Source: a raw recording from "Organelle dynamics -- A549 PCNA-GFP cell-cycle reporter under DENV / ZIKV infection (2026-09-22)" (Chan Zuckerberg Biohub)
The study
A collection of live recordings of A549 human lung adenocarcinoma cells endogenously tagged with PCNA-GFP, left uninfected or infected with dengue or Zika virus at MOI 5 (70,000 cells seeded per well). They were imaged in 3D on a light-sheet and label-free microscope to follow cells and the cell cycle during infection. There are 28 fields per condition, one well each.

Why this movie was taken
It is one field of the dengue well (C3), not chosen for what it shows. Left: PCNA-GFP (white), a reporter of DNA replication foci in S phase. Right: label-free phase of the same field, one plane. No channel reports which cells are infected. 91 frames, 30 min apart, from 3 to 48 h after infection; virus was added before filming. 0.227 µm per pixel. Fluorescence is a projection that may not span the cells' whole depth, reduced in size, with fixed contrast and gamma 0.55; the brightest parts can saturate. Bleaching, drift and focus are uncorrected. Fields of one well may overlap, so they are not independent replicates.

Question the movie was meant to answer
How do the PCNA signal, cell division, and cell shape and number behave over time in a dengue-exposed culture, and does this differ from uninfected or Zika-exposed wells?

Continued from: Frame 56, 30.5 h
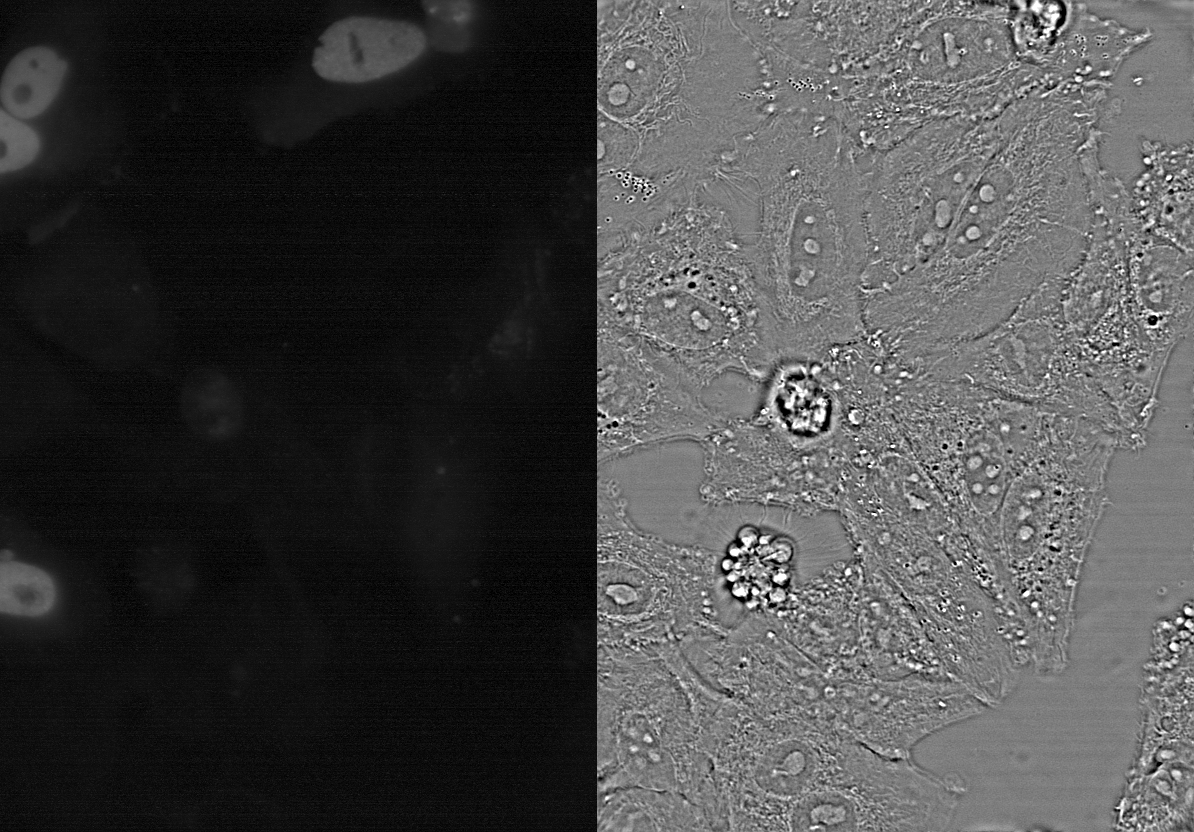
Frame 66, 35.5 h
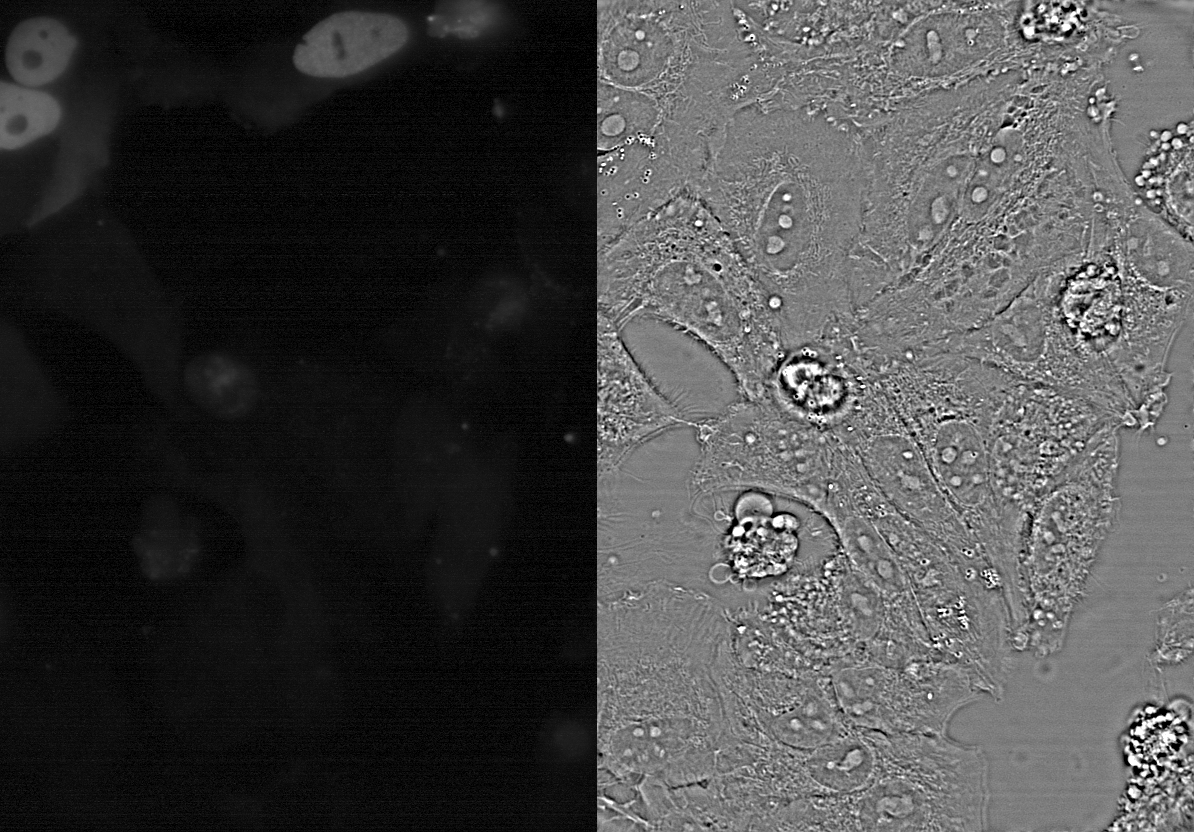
Division and death continue side by side. An untagged cell on the island's free margin is still flat at 33.0 h, a sphere on radiating retraction fibres at 34.0 h, and two elongating bodies at 34.5 h. By 35.5 h these have re-spread as two granular cells. Its faint fluorescence fills the sphere, which fits mitosis with the envelope broken down.

Meanwhile a granular cell at the lower right edge contracts on trailing strands by 34.0 h into a persistent cluster. Another, in the upper right part of the island, is still spread at 34.5 h but a compact, blebbed ball by 35.5 h, probably early apoptosis. The cell that blebbed at 30.0 h has not re-spread; it now bears a few large, pale blisters, suggesting its membrane is failing as in secondary necrosis.

The tagged nucleus whose foci faded at 18.5 h stays smooth and undivided, now 17 h later. Arrest with incompletely copied DNA or a prolonged G2 are both possible; the isolated one leaves the field. More deaths now accumulate, plausibly from dengue, but this field alone cannot show that.

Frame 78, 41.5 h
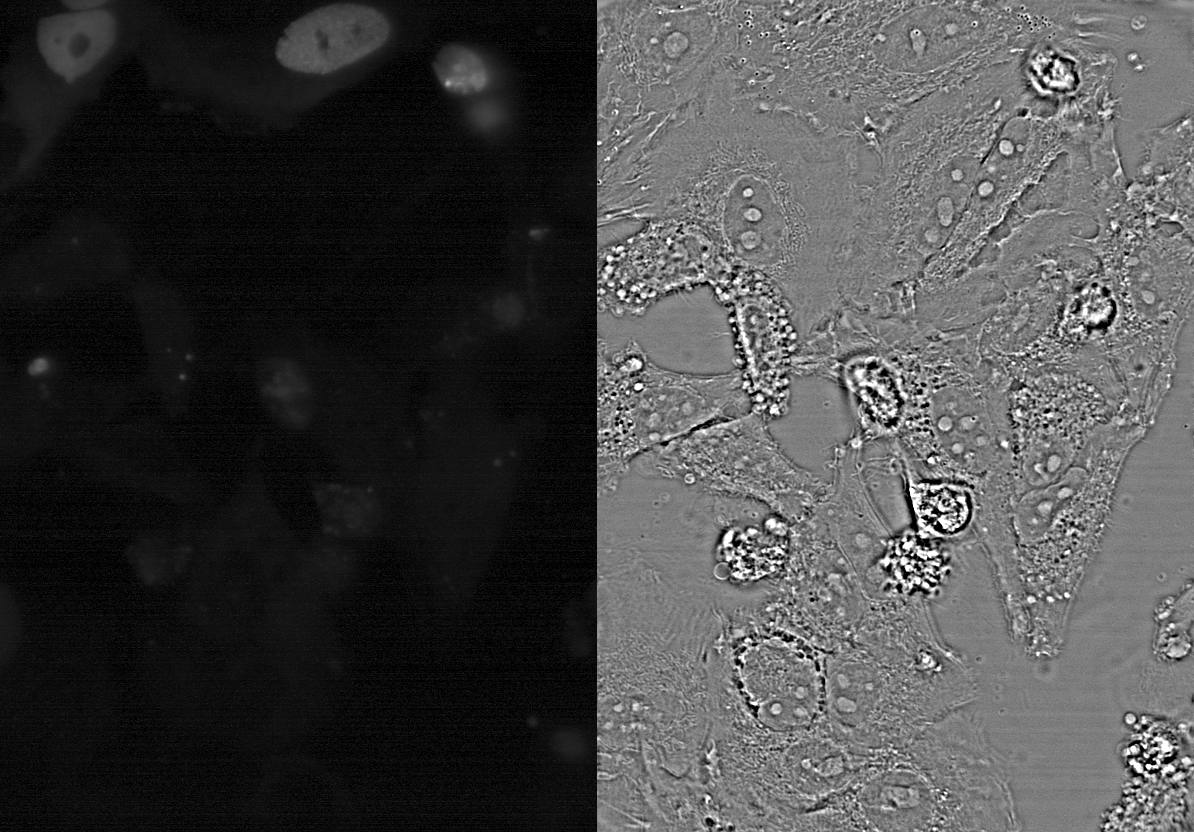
The culture still divides while it loses cells, now often next to earlier corpses. Beside the central corpse, a cell that is flat at 36.5 h contracts and blebs by 37.5 h, then is a tight ball from 38.5 h without re-spreading, which fits apoptosis. A neighbour draws up into an angular body by 40.5 h and is rounded and tethered by a strand at 41.5 h; this could be death or mitotic rounding.

Beside the gap, a cell cut off by the field's edge is a sphere on retraction fibres at 36.0 h and has re-spread with beaded margins by 37.0 h, probably another division. A second untagged cell there contracts onto retraction fibres at 39.5 h, is waisted at 40.0 h and is two elongated bodies by 40.5 h. They carry faint fluorescence and bead-studded margins at 41.5 h, so they are most likely daughters.

The blistered cell loses its pale blisters, probably by rupture or collapse. A lower cell gathers dark vesicles in a ring around its nucleus, perhaps stress, but not dengue-specific.

The tagged nucleus that lost its foci by 18.5 h stays smooth and undivided, so a lasting arrest is likely, though whether in S or G2 is unknown. Clustered death could reflect local viral spread, but infection remains unmarked.

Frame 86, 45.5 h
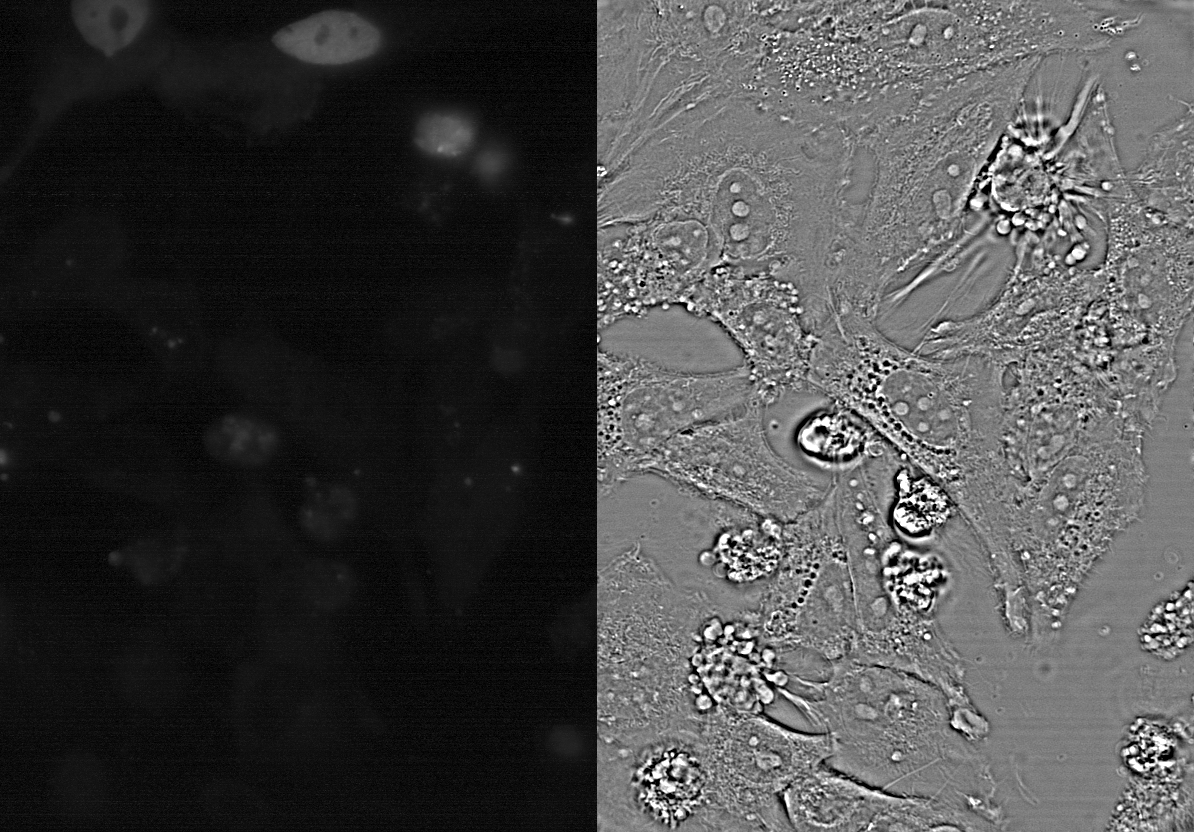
Death gathers pace in this field, although division has not stopped. A cell at the lower edge of the island blebs by 44.0 h and is a compact ball by 45.0 h. Between 45.0 and 45.5 h, two more spread cells collapse: one near that ball, and one in the upper right that tears open a gap and hangs on taut retraction fibres. The second drags the PCNA-containing remains along, so they were probably attached to it. Bleb clusters rather than smooth spheres favour apoptosis, with actomyosin contraction outpacing adhesion, but recovery is not excluded.

Beside the ball, an untagged cell that is flat at 43.5 h is smoothly rounded on retraction fibres at 44.0 h. By 45.0 h it has flattened with a new border through it, most likely two daughters partly outside the field.

The tethered body stays round for four hours without dividing, then crumples, so death now fits better than mitosis. The upper-right corpse loses its compact form by 45.0 h, through disintegration or perhaps engulfment. The bead-studded pair at the gap flattens and shows nucleoli, confirming them as daughters. The vesicle ring is gone by 42.0 h, so it was transient. Both bright tagged nuclei stay smooth and undivided. Late, clustered death suits dengue, but neighbour stress or light damage remain possible.

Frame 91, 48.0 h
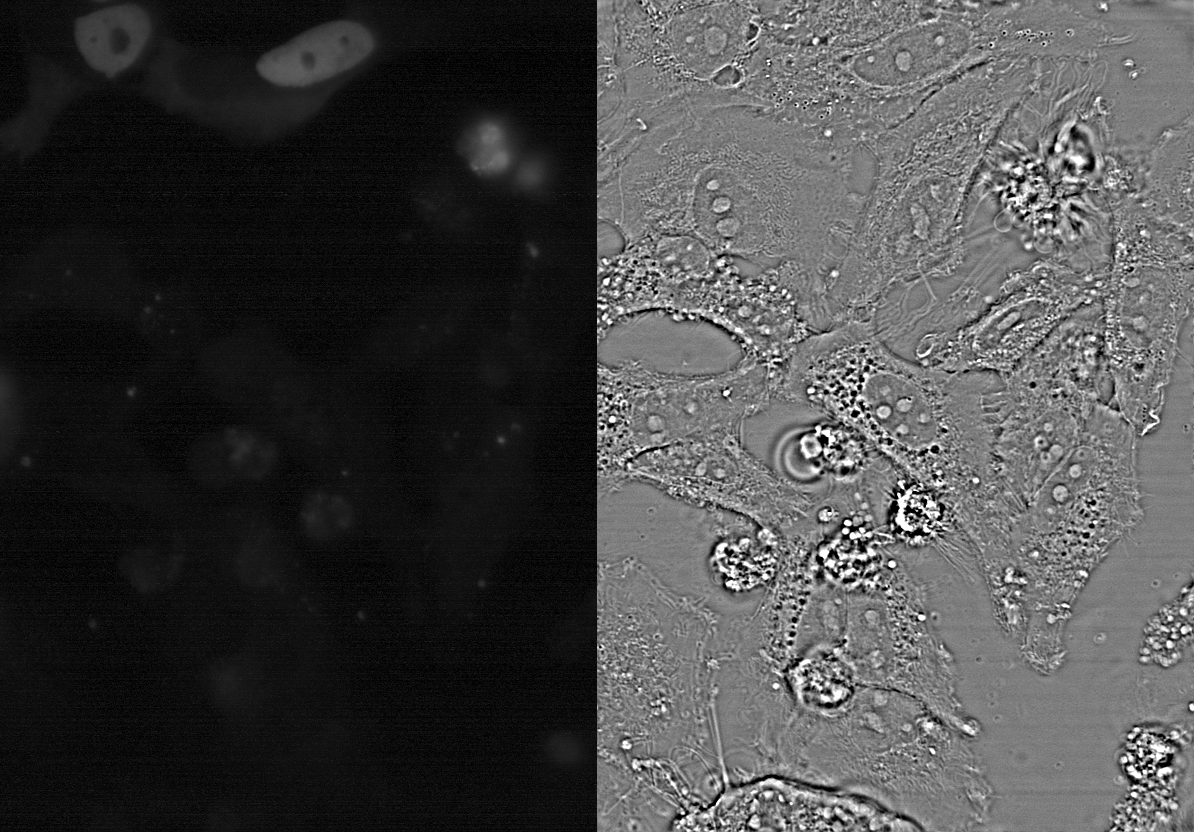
The culture keeps losing cells, with no clear mitosis in these last hours. Neither cell that collapsed by 45.5 h re-spreads: the lower one tightens into a compact ball by 46.5 h, and the upper-right one becomes a spiky cluster, shedding or inflating two smooth spheres that vanish by 47.5 h. This supports apoptosis for both. An older central corpse swells a large pale blister by 47.5 h, probably as its membrane fails in secondary necrosis.

The ball at the island's lower edge instead loosens into granules around a clear nucleus by 46.5 h, so my reading of it as dying is less secure, though it is lost from view by 47.5 h. Beside it, the cells that had re-spread at 45.0 h contract and bleb from 46.5–47.0 h; a thick, wrinkled mass trailing fibres fills their place by 47.5 h, its fate unresolved.

Both bright tagged nuclei stay smooth and undivided. Late death beside surviving, recently dividing cells fits dengue, but without an infection marker, cause remains unproven.

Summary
In A549 cells, PCNA reports the host cell cycle: smooth in G1 and G2, gathered into foci in S, cell-wide in mitosis. Dengue replicates in the cytoplasm and has no marker here. One S-phase cell showed coarsening foci until 8.0 h, smooth PCNA by 8.5 h, mitosis by 9.5 h and two daughters by 10.0 h, whose nuclei recovered by 11.0 h. Two other cells gained fine foci by 12.5 h, but these faded instead of coarsening: one nucleus was nearly smooth by 18.5 h, the other by about 27 h. Cells with almost no PCNA-GFP divided repeatedly between about 20 and 45 h, rounding on retraction fibres and then re-spreading as cortical tension fell and adhesions regrew. Lasting blebbing collapse began at 24.5–25.0 h and became frequent after 30 h, leaving several corpses in and around the central island by 48.0 h. This fits apoptosis, some of it followed by membrane failure. Flat cells with clear nucleoli still survived among the corpses.

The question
This movie answers the question partly. It shows that dengue exposure did not stop S entry or division in this field: S phase to mitosis at 3.0–10.0 h, S entry at 12.5 h, and further divisions until about 45 h. Two tagged cells entered S but never showed its late pattern, and the one that stayed in view had not divided by 48.0 h. Shape changed from mostly spread to repeated irreversible collapse, clearest at 25.0–26.5, 30.5, 37.5 and 45.5–48.0 h. Net cell number was not counted, and cells crossed the field's edges. Three fields of the uninfected well closed their open substrate by 27 h with few corpses. This field kept gaps and gathered corpses, as did a second dengue field; one Zika field closed, then also lost cells. That suggests more death after exposure, but with one well per condition, different starting densities and no infection marker, it does not prove it.

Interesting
1. Two tagged cells loaded PCNA foci near 12.5 h that faded without the large foci that normally end S phase (PMC5464964). Two uninfected cells followed throughout S kept foci for about 17 and 20 h, ending coarse. Dengue-exposed replication may have stopped part-way, or late S was missed between frames. Confidence is high for the fading, moderate for arrest, low for dengue as cause. EdU pulses, DNA content, γH2AX and dengue NS3 staining, matched to tracks and mock wells, would test it.

2. Two tagged sisters born at 10.0 h broke up within about 1.5 h of each other (25.0–26.5 h). They may have inherited infection or similar levels of death-pathway proteins, or one may have stressed the other. Confidence is high for the deaths and kinship, low for the reason. Lineage tracking with caspase and infection reporters would test whether sisters die closer together than unrelated neighbours.

3. A cell blebbing heavily at 3.0 h had lost most of its blebs by 13.5 h and re-spread. Blebbing alone therefore does not prove death; it may reflect delayed spreading after plating or recovery from stress. Confidence is fairly high for recovery, low for its cause. Annexin V, caspase sensors and ROCK inhibition could separate these.

